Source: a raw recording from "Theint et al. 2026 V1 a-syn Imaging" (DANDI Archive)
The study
Thy1-jRGECO1a mice were injected in primary visual cortex (V1) with alpha-synuclein pre-formed fibrils, which seed aggregates in neurons, or with a control solution. They were imaged awake through a cranial window over the following months, to model early Lewy body dementia.

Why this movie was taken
It is one of many recordings of spontaneous and visually evoked activity, and was not chosen for what it shows. Mouse 967, awake and head-fixed before a black screen, 5 months after injection; fibril or control is not stated. Two-photon imaging of upper-layer V1; depth not given. Left: jRGECO1a fluorescence (shown in grey), which brightens when neurons and their processes fire; it does not report aggregates. Right: dF/F of the same field against each pixel's 30th percentile in this clip, 0% black to +69% white; faint flickering grain is photon noise. No stimulus. The clip covers 59.6 s, 150 frames about 0.4 s apart, each averaging 4 raw frames taken at 10 Hz; it is an excerpt (raw frames 593-1192 of 3000). Pixels 1.1 µm. Sideways shifts were aligned (largest 5 raw px); motion in depth and bleaching are uncorrected. Brief events are blurred; the picture may be rotated or mirrored.

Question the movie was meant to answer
What spontaneous activity do V1 neurons show in this mouse, and where and when does it occur?

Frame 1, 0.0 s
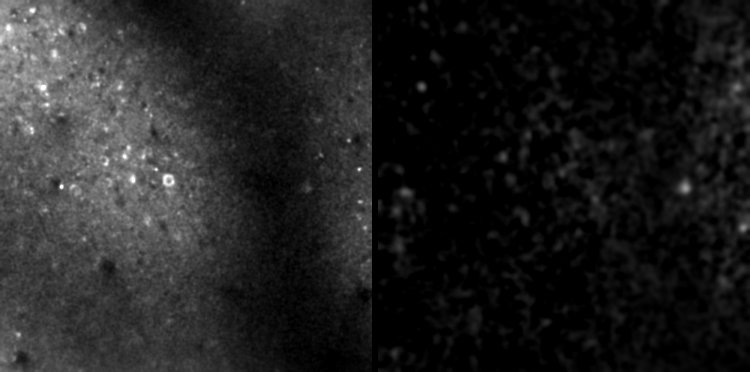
The excitatory neurons of upper-layer V1 are mostly quiet as the clip opens, with only a few small sites above their own baseline. Thy1 drives jRGECO1a mainly in pyramidal cells. When these cells spike, calcium enters through voltage-gated channels and the sensor brightens within tens of milliseconds. It dims quickly once firing stops: in V1 of Thy1-jRGECO1a lines the half-decay was about 0.11–0.18 s [PMC6181368]. Each 0.4 s frame therefore sums recent firing, and a signal that lasts several frames probably means continued spiking. A nuclear export signal keeps the sensor out of the nucleus, which explains the ring-shaped soma near the middle of the field. The haze between somata is neuropil, the mixed dendrites and axons. The broad dark band is probably the shadow of a surface vessel, and the small dark holes are probably vessels in cross-section or unlabelled cells.

Steady brightness is not activity. The conspicuous ring cell shows almost no dF/F, and some compact bright puncta may be sensor accumulated in lysosomes, as reported in these mice [PMC6181368]. The clearest rise is in a faint, soma-sized spot at the far margin of the shadow, with weaker ones at the field's edge and in the bright neuron-rich area.

With no stimulus, any firing should come from recurrent cortical input, thalamus and arousal or movement. The recording asks whether it stays sparse or becomes synchronous; it cannot reveal whether this mouse carries aggregates.

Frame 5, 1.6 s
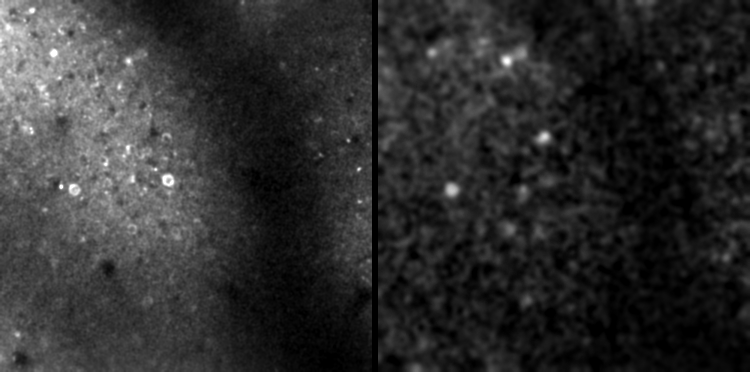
Individual V1 neurons now fire in a loose sequence while most of their neighbours stay quiet. The strongest is a ring-shaped cell close to the conspicuous steady ring: its calcium climbs at 0.8 s, peaks at 1.2 s and is already falling at 1.6 s, probably after a short burst. Two smaller sites nearby brighten at that peak and fade with it, so there is some local overlap. By 1.6 s a different soma, faintly visible since the start, has lit up across the neuron-rich area. Near the shadow's edge, one cell rises at 0.4 s, fades, then weakly returns beside a brighter neighbour.

These staggered transients suggest sparse firing by separate cells, perhaps with shared recurrent input, rather than one synchronous volley. The opening spot beyond the shadow has faded, as a brief calcium transient would. A diffuse rise also builds, first across the shadow at 0.8–1.2 s and then in the neuron-rich area, where it stands about 13% above baseline at 1.6 s. Shared neuropil input could produce it. Steady puncta and soma outlines barely change, so motion in depth is the weaker explanation.

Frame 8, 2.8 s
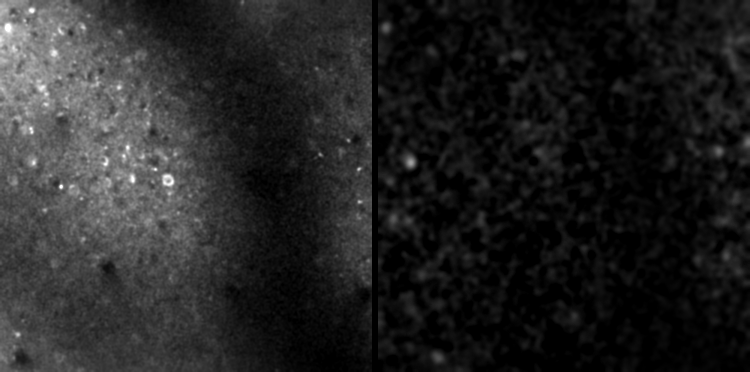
Activity passes to a new set of V1 neurons, then the local population falls nearly quiet. The two ring cells active at 1.6 s dim at 2.0 s and their calcium is nearly back to baseline by 2.4 s. The pair beside the shadow holds its signal through 2.0 s, then drops quickly. Meanwhile another site in the neuron-rich area brightens at 2.0 s, and by 2.4 s it has given way to a different soma near the field's edge, which is still decaying at 2.8 s. A few weak sites appear across the shadow at 2.4 s.

The diffuse signal lasts through 2.0 and 2.4 s, then falls by 2.8 s, strengthening the case for a brief neuropil rise. Many axons and dendrites were probably active together, while only a few somata showed clear transients, in shifting combinations. The broad, abrupt fall could also include motion in depth, so it does not prove coordinated shutdown.

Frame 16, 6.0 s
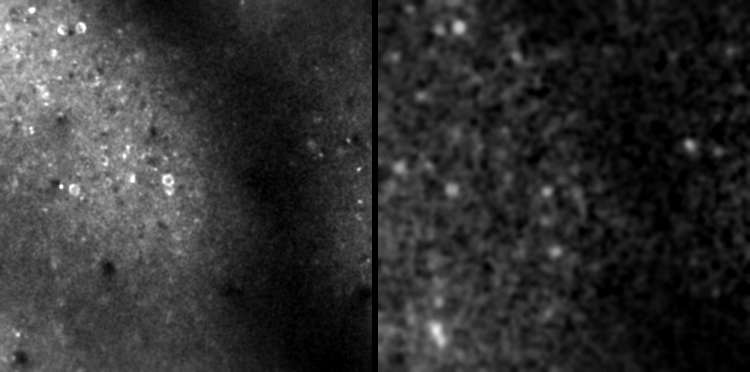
V1 moves from near silence to a second broad episode, about as strong as the one around 2.0 s. At 3.2 and 4.0 s almost no cells rise above baseline. At 4.4 s two separated neurons show transients, one in the neuron-rich area and one at the shadow's edge; by 4.8 s the first is fading and the second is nearly gone. The ring-shaped cell beside a bright punctum, active at 1.6 s, rises at 4.8 s, peaks at 5.2 s, drops out at 5.6 s and is raised again at 6.0 s, probably in two small bouts. A cell across the shadow, weak from 4.0 s, is stronger at 5.6 s and still active at 6.0 s.

At 6.0 s several somata are elevated together, including a neighbouring pair of rings near the field's edge, amid a diffuse rise of about 10% that began by 5.6 s and is strongest on the neuron-rich side. Shared recurrent input or an arousal change probably raises neuropil activity and brings some cells to threshold. The steady puncta and the conspicuous ring's outline look much the same, which argues against a large focus shift.

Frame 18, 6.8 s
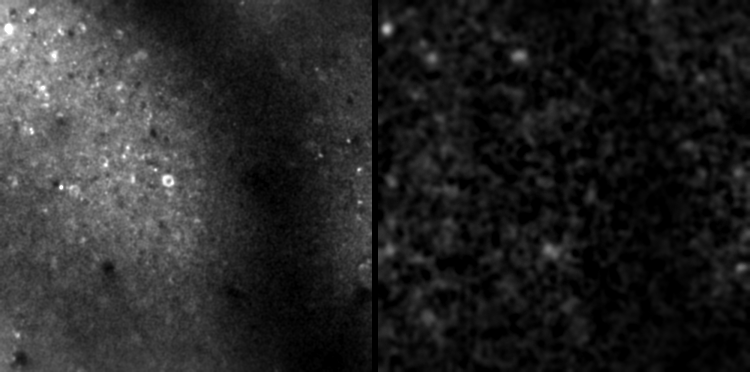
The broad episode at 6.0 s subsides over about a second, and V1 returns to firing in a few separate cells. By 6.4 s calcium has dropped sharply in the paired rings, in the cell touching the conspicuous steady ring and in the active cell across the shadow; the ring beside the bright punctum fades more slowly. The diffuse neuropil signal falls more gradually, and about half of it remains at 6.8 s. Shared input is probably waning rather than over, and the steady puncta hold their brightness, so motion in depth explains this fall less well.

The cells do not all peak together. One near the shadow's edge, already raised at 6.0 s, peaks at 6.4 s and is fading at 6.8 s, while another in the dimmer tissue flashes only at 6.4 s. By 6.8 s a cell at the corner of the neuron-rich area has brightened strongly, along with a fainter soma beside the shadow. This suggests overlapping but staggered recruitment rather than one synchronous volley.

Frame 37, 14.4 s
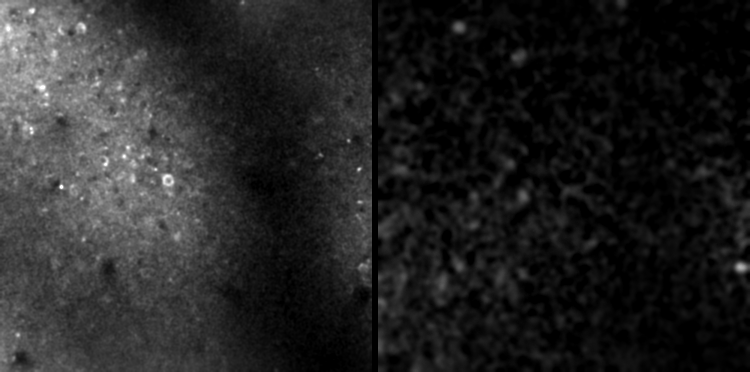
V1 keeps firing sparsely, with brief near-silent spells and a changing set of active neurons. By 8.0 s most cells are at baseline, except for the fading corner cell and a weak signal in the ring beside the bright punctum. At 8.4 s that ring flares intensely and is weak again at 8.8 s, as expected from a short burst and a sensor that loses half its signal in under 0.2 s. Through 8.8–9.6 s a cell at the field's edge and a soma next to the conspicuous steady ring stay bright, with a neighbour of the latter raised too. Transients this long probably mean repeated firing. By 10.4 s only a weak residue remains, and the ring is raised once more at 10.8 s. One edge cell stands out at 12.0 s, and by 13.2 s widely separated neurons are active on both sides of the shadow. At 13.6 s the brighter of the paired rings seen at 6.0 s fires again, and is fading by 14.4 s.

Some sites recur: the cell across the shadow at the field's far margin and one in the neuron-rich area, both faintly or clearly raised at 6.8 s, are raised again at 14.4 s, so participation may be uneven.

Diffuse signal clears by 7.2 s and returns at 8.4–8.8 and 12.8–13.2 s. The later rise could be shared neuropil input, but it reaches into the shadow, so blood-volume changes could contribute.

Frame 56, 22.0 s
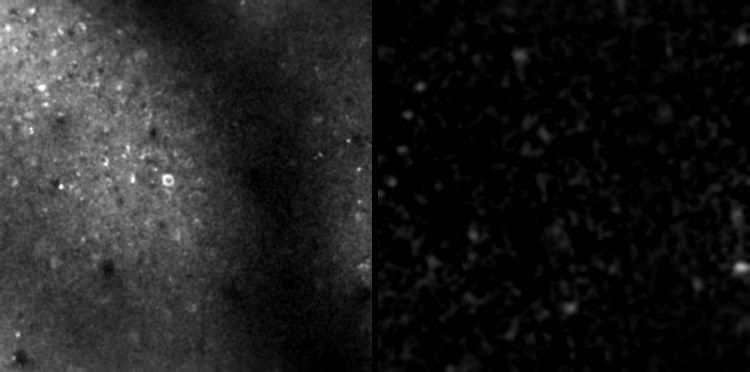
V1 keeps handing activity from one small set of neurons to another, through a series of strong single-cell transients rather than a population burst. A cell near the conspicuous ring flares only at 14.8 s and another neuron-rich-area soma only at 16.0 s, while several scattered somata are weakly raised at 15.6 s and mostly faded by 16.8 s. At 18.4 s the ring touching a bright punctum, which flared at 8.4 s, brightens intensely while its neighbours barely change. These events probably reflect brief spike bursts driven by inputs specific to each cell. The ring is weak by 18.8 s and near baseline by 19.6 s, then raised at 20.4 s and weakly at 20.8 s, suggesting a second, smaller bout.

By 19.6 s activity has shifted to cells across the shadow, one now visible as a ring, and at 21.2 s a soma on the shadow side of the conspicuous ring fires alone. The far-margin cell seen at 14.4 s is active again at 22.0 s after dropping out between, and one neuron-rich site is repeatedly raised, strengthening the case for uneven participation.

Diffuse signal fluctuates, then falls widely by 22.0 s while individual cells remain active. Neuropil input may have waned without silencing these cells.

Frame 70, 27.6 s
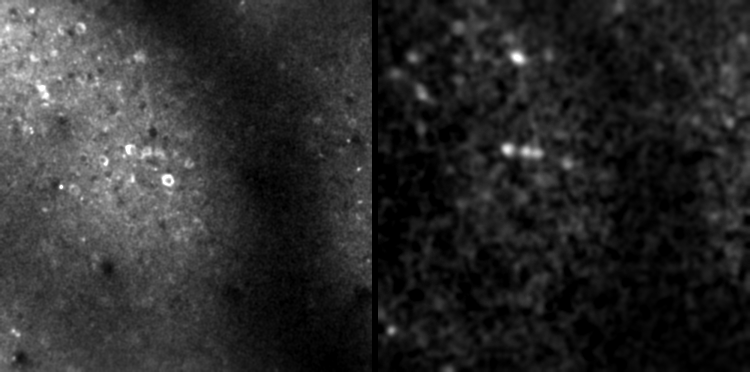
V1 keeps passing sparse activity between small groups, then fires two local neurons together. Two adjoining somata near the shadow's edge take turns: one, faint at 22.0 s, brightens strongly at 22.8 s; its neighbour flares at 23.6 s while almost everything else is silent; and the first returns at 26.4 and 27.6 s. This is consistent with separate firing bouts in repeatedly recruited cells. A site across the shadow recurs at 22.8 and 24.8 s, a neuron-rich-area soma fires at 25.6 s, and the far-margin cell has faded by 22.8 s.

At 27.2 s two somata in a short row near the conspicuous steady ring jump from near baseline to the strongest signals in the field, with very little diffuse signal around them. By 27.6 s both are dimming, and a soma between them has brightened. The same two were weakly raised together at 9.6 s, so shared local input is plausible. Steady puncta in this area keep their brightness, so motion in depth is an unlikely main cause.

Diffuse signal rises at 22.8, 25.6 and 27.6 s, with near-silence at 24.0 and 26.8 s, so neuropil input may come in brief waves. It follows rather than leads the paired somatic transient.

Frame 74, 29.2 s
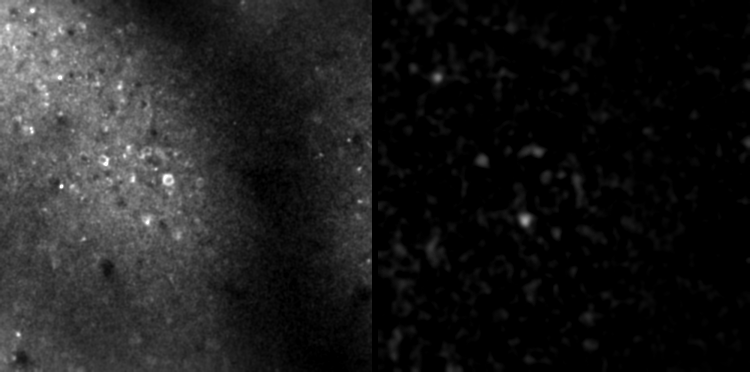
V1 passes activity through several single neurons, then falls nearly quiet. The recurrent soma at the shadow's edge stays bright through 28.0 s, when another cell flashes nearby, and both are weak by 28.4 s. A neighbour of the conspicuous ring peaks at 28.4 s and has faded at 28.8 s. A neuron-rich-area soma nearer the field's corner is bright at 28.4 and 28.8 s, and a cell on the other side of the ring peaks at 28.8 s; both are decaying at 29.2 s. These staggered peaks fit sparse firing driven by partly different inputs.

The row of somata loses its signal by 28.0 s, then weakly returns at 28.8 s. A fall within one frame is what firing that simply stops would give, since half-decay in Thy1-jRGECO1a V1 is only about 0.11–0.18 s [PMC6181368], and the return is probably a second, smaller bout. The conspicuous ring brightens modestly, by about 20% at 28.0 s, roughly half of which matches the diffuse rise around it. A small local shift in depth could add to that change, but steady puncta nearby keep their brightness. Diffuse signal flickers, then drops widely by 29.2 s, consistent with waning neuropil input.

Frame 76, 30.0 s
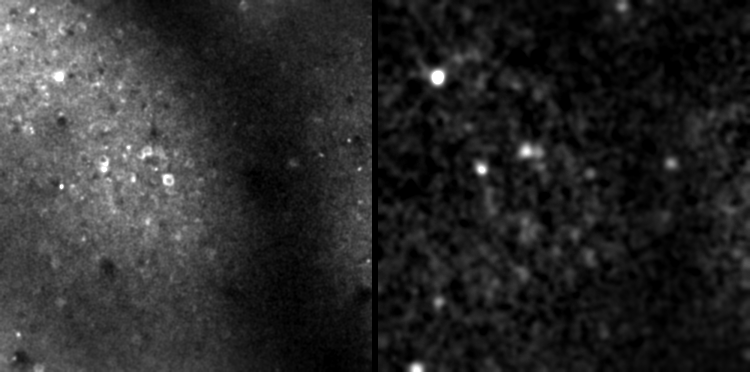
V1 leaves the lull and recruits a scattered set of neurons within about 0.8 s, led by one strong somatic transient. The neuron-rich-area soma that was decaying at 29.2 s climbs at 29.6 s and by 30.0 s is the strongest and largest signal in the field. Its signal never cleared between, so renewed spiking on top of continuing activity would explain this. Two sites near the conspicuous ring also climb: one in the earlier row of somata, and a small cell abutting another ring, which is nearly as bright at its centre and whose signal moves off that ring onto its neighbour. Separate cells across the shadow and at the field's edge appear at 30.0 s, while the cell prominent at 29.2 s has faded by 29.6 s.

Diffuse signal rises as these cells peak, so shared input probably helps recruit them. The steady puncta on the whole keep their brightness, so depth motion is an unlikely main cause of this recruitment.

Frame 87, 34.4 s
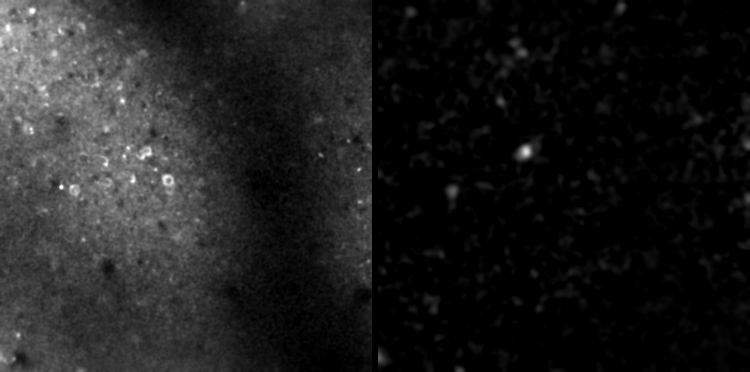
V1 keeps its sparse pattern, but one local pair of neurons now fires repeatedly while activity moves around it. The intense signal of the soma that led at 30.0 s lasts through 30.4 s and is mostly cleared by 30.8 s, as expected after a burst ends. Two adjoining somata in the row near the conspicuous ring trade dominance, one stronger at 30.0 s, its neighbour at 30.8 s, the first again at 32.0 s. That first cell is nearly at baseline at 33.6 s and strong again at 34.4 s, probably from a further bout.

Meanwhile two cells across the shadow rise by 31.6 s, with one persisting to 32.0 s. A neighbour of the conspicuous ring follows at 32.8 s, while a cell at the field's edge stays bright from 32.8 to 33.6 s and scattered neuron-rich-area cells join at 33.6 s. These staggered transients again suggest separate recruitment.

Diffuse signal fluctuates and is very low at 34.4 s, so this cell's transient does not require broad neuropil activity. Steady puncta in this area change little, so the pair's alternation is probably real firing, and the weakly raised ring beside a steady punctum at 34.4 s is probably a small bout of its own.

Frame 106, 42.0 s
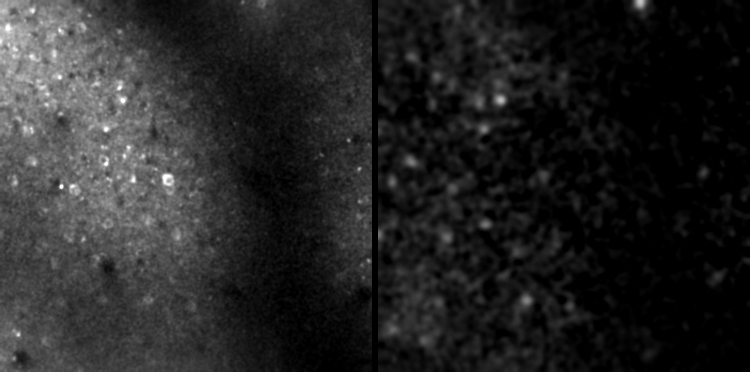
V1 shifts from firing in single cells to its most widely shared somatic activity since about 30 s, mostly within the neuron-rich area. The active member of the local pair falls quiet by 35.6 s, when the ring beside the steady punctum brightens strongly; it peaks at 36.0 s, joined by a cell across the shadow, and is decaying at 36.4 s. Its weak rise at 34.4 s had already lapsed, so this is a separate, larger bout.

After near-silence at 36.8 s, several neurons appear together by 38.0–38.4 s. One then flares at 39.6 s, and its faintly raised neighbour takes over at 40.8 s. A soma in the row near the conspicuous ring, also in the 38.4 s group, flares alone at 40.4 s. It is still bright at 40.8 s, when another cell of that group returns intensely. Two further cells, one at the field's margin and one beyond the conspicuous ring, peak at 41.2 s. This suggests renewed bursts in a recurring, staggered set, perhaps driven by shared recurrent input.

At 40.8 s tissue across the shadow is nearly silent, so recruitment is regional, though tilt or depth motion could exaggerate this contrast. By 42.0 s those strong transients have mostly faded while weaker neuron-rich cells and diffuse, probably neuropil, signal rise there. The somatic peak therefore did not coincide with this broad rise.

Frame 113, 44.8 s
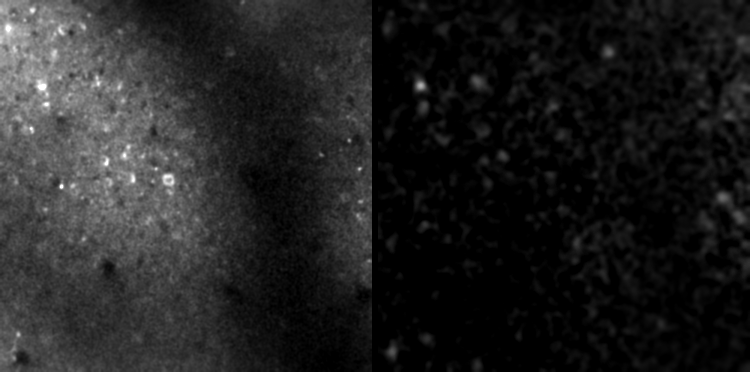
V1 briefly recruits neurons across much of the neuron-rich area, then hands firing to a different local set. After diffuse signal drops at 42.4 s, a lone cell across the shadow flares and another near the far margin follows at 42.8 s. Diffuse signal then rebuilds, and by 43.2 s several separated somata are raised together, including the ring beside the steady punctum and a cell already active at 42.0 s. Here somatic and probable neuropil activity do rise together, unlike at 40.8 s, so shared input is plausible. At 43.6 s a cell at the field's margin, which also fired at 41.2 s, gives the strongest transient of this stretch, although the diffuse signal has already fallen.

By 44.0 s most of those transients have faded, yet other neurons are bright, including one of two close neighbours. It decays while its partner becomes the brighter by 44.8 s, suggesting staggered bursts.

At 44.8 s diffuse signal is low in the neuron-rich area and slightly raised across the shadow. The steady puncta there are at least as bright as before, so defocus does not readily explain this small regional difference.

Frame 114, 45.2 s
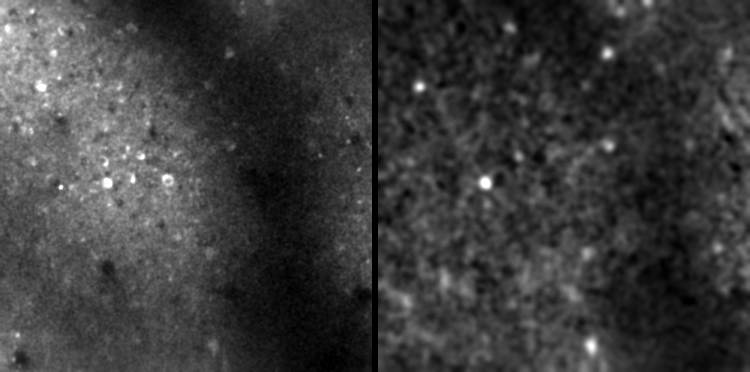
V1 leaves the brief lull and recruits widely separated neurons within 0.4 s, during the largest diffuse rise so far. A soma lying between the conspicuous ring and the ring beside the steady punctum goes from almost no dF/F to the brightest signal in the field, and its body now looks filled. A fast spike burst is the likeliest cause, since dense cytoplasmic calcium signal can obscure the darker nucleus. A second, previously silent cell at the shadow's far end rises strongly, as does another within the shadow. Two cells already raised at 44.8 s, the brighter of the close pair and one beside the shadow, stay active or strengthen, so new cells join ongoing activity.

Diffuse signal rises about 18% across the field, so shared neuropil input may accompany this recruitment. However, the rise is larger within and beyond the shadow, at about 21%, than in the neuron-rich area, at 14%, and even a vessel hole brightens, so changed light transmission near the surface vessel could contribute. Several steady puncta dim, mainly across the shadow, where one near the far margin disappears. Tissue moving in depth therefore probably contributes, and could exaggerate even the brightest soma until its decay is seen.

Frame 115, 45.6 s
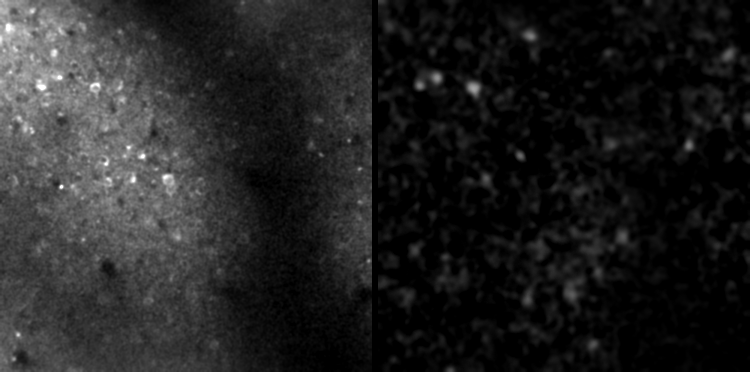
V1's widespread recruitment collapses within 0.4 s, leaving a few separate neurons in the neuron-rich area. The brightest soma, between the two reference rings, falls to about a third of its peak and changes from a filled body to a faint ring. The cell at the shadow's far end and the active cells beside and within the shadow also nearly vanish. Thy1-jRGECO1a in V1 loses half its signal in about 0.11–0.18 s [PMC6181368], so such falls fit brief bursts that have ended, and a short burst remains a good explanation for that soma.

A return of the tissue to its earlier depth explains the collapse less well. The puncta that dimmed across the shadow are still dim, and the one near the far margin is still missing, although the diffuse signal has dropped from about 18% to 2%. The plane has therefore probably stayed slightly shifted while the activity ended, or the light path changed briefly at 45.2 s.

Another soma now stands out as a distinct ring with raised dF/F, while one cell of a close pair dims and its neighbour brightens. These are probably new, staggered transients, although the shifted plane may help reveal the ring.

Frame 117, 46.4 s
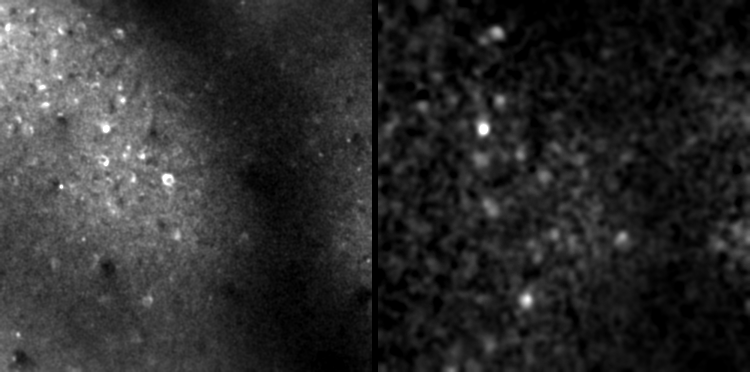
V1 hands activity to a different set of neurons, led by a soma in the neuron-rich area that is clearly raised at 46.0 s and intensely bright, apparently filled, at 46.4 s. Its rise began while the steady puncta across the shadow were still visible, so a spike burst is likely. A soma in the dimmer tissue appears suddenly at 46.4 s, while a cell beside the shadow stays raised throughout, suggesting sustained or repeated firing.

The ring prominent at 45.6 s has lost much of its signal by 46.0 s, and a soma toward the field's corner flares only at 46.0 s. Both changes fit brief bursts followed by this sensor's fast decay, so they need no movement to explain them.

Diffuse signal rebounds widely at 46.4 s, which could be shared neuropil input. However, puncta across the shadow dim further and the conspicuous ring becomes a sharper, closed outline, so a depth shift probably contributes to this broad rise and perhaps to the sudden soma.

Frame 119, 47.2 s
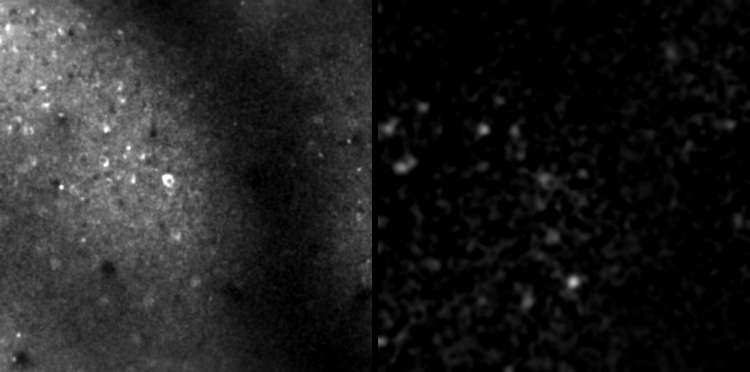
V1 hands activity between single neurons as diffuse signal falls, while the soma that led at 46.4 s keeps firing. Its signal is still nearly as strong at 46.8 s and only partly reduced at 47.2 s. Because the sensor halves within about 0.2 s once spiking stops, a decline this slow points to continued, weakening firing rather than one burst decaying. The soma in the dimmer tissue instead strengthens to the brightest signal at 46.8 s, with a distinct ring outline, although diffuse signal has already dropped. This makes firing a likelier cause of its appearance than a depth shift.

An elongated site in the neuron-rich area brightens only at 46.8 s, while a site at the field's edge rises then and persists at 47.2 s.

By 47.2 s the dimmer-tissue soma has almost vanished and a nearby cell has appeared. A handover is likely, since a drop to about a quarter within 0.4 s is within the sensor's speed. The conspicuous ring also changes outline, so a small shift in depth could add to either change.

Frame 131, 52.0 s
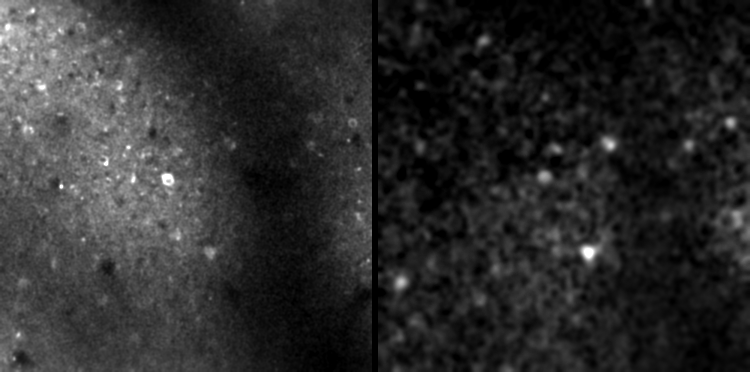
V1 passes strong transients through several single neurons, with one cell firing for seconds, then shifts activity toward the shadow. The soma that led at 46.4 s, still raised at 47.2 s, is intensely bright and filled again from 47.6 to 48.4 s, weaker at 48.8 s and near baseline by 49.6 s. It has therefore been active for about three seconds, far longer than the sensor's decay, which points to sustained or repeated spiking.

A second soma there is bright at 48.8 and 49.6 s, weak at 50.4 s, then bright again at 51.2 s beside an adjoining cell, while a third soma toward the field's edge gives the strongest signal of that frame. Diffuse signal is low at 51.2 s, so this firing does not need broad neuropil activity; a local recurrent drive is possible.

At 49.6 s separate cells fire on both sides of the shadow, the strongest across it. By 52.0 s the 51.2 s cells have faded, while a soma at the shadow's edge flares and a distinct ring appears across the shadow. The cell that was strong there at 49.6 s weakly returns, adding to the uneven participation. Diffuse signal rises mainly in the dimmer tissue and at the far margin, so tilt or depth motion could contribute to this regional shift.

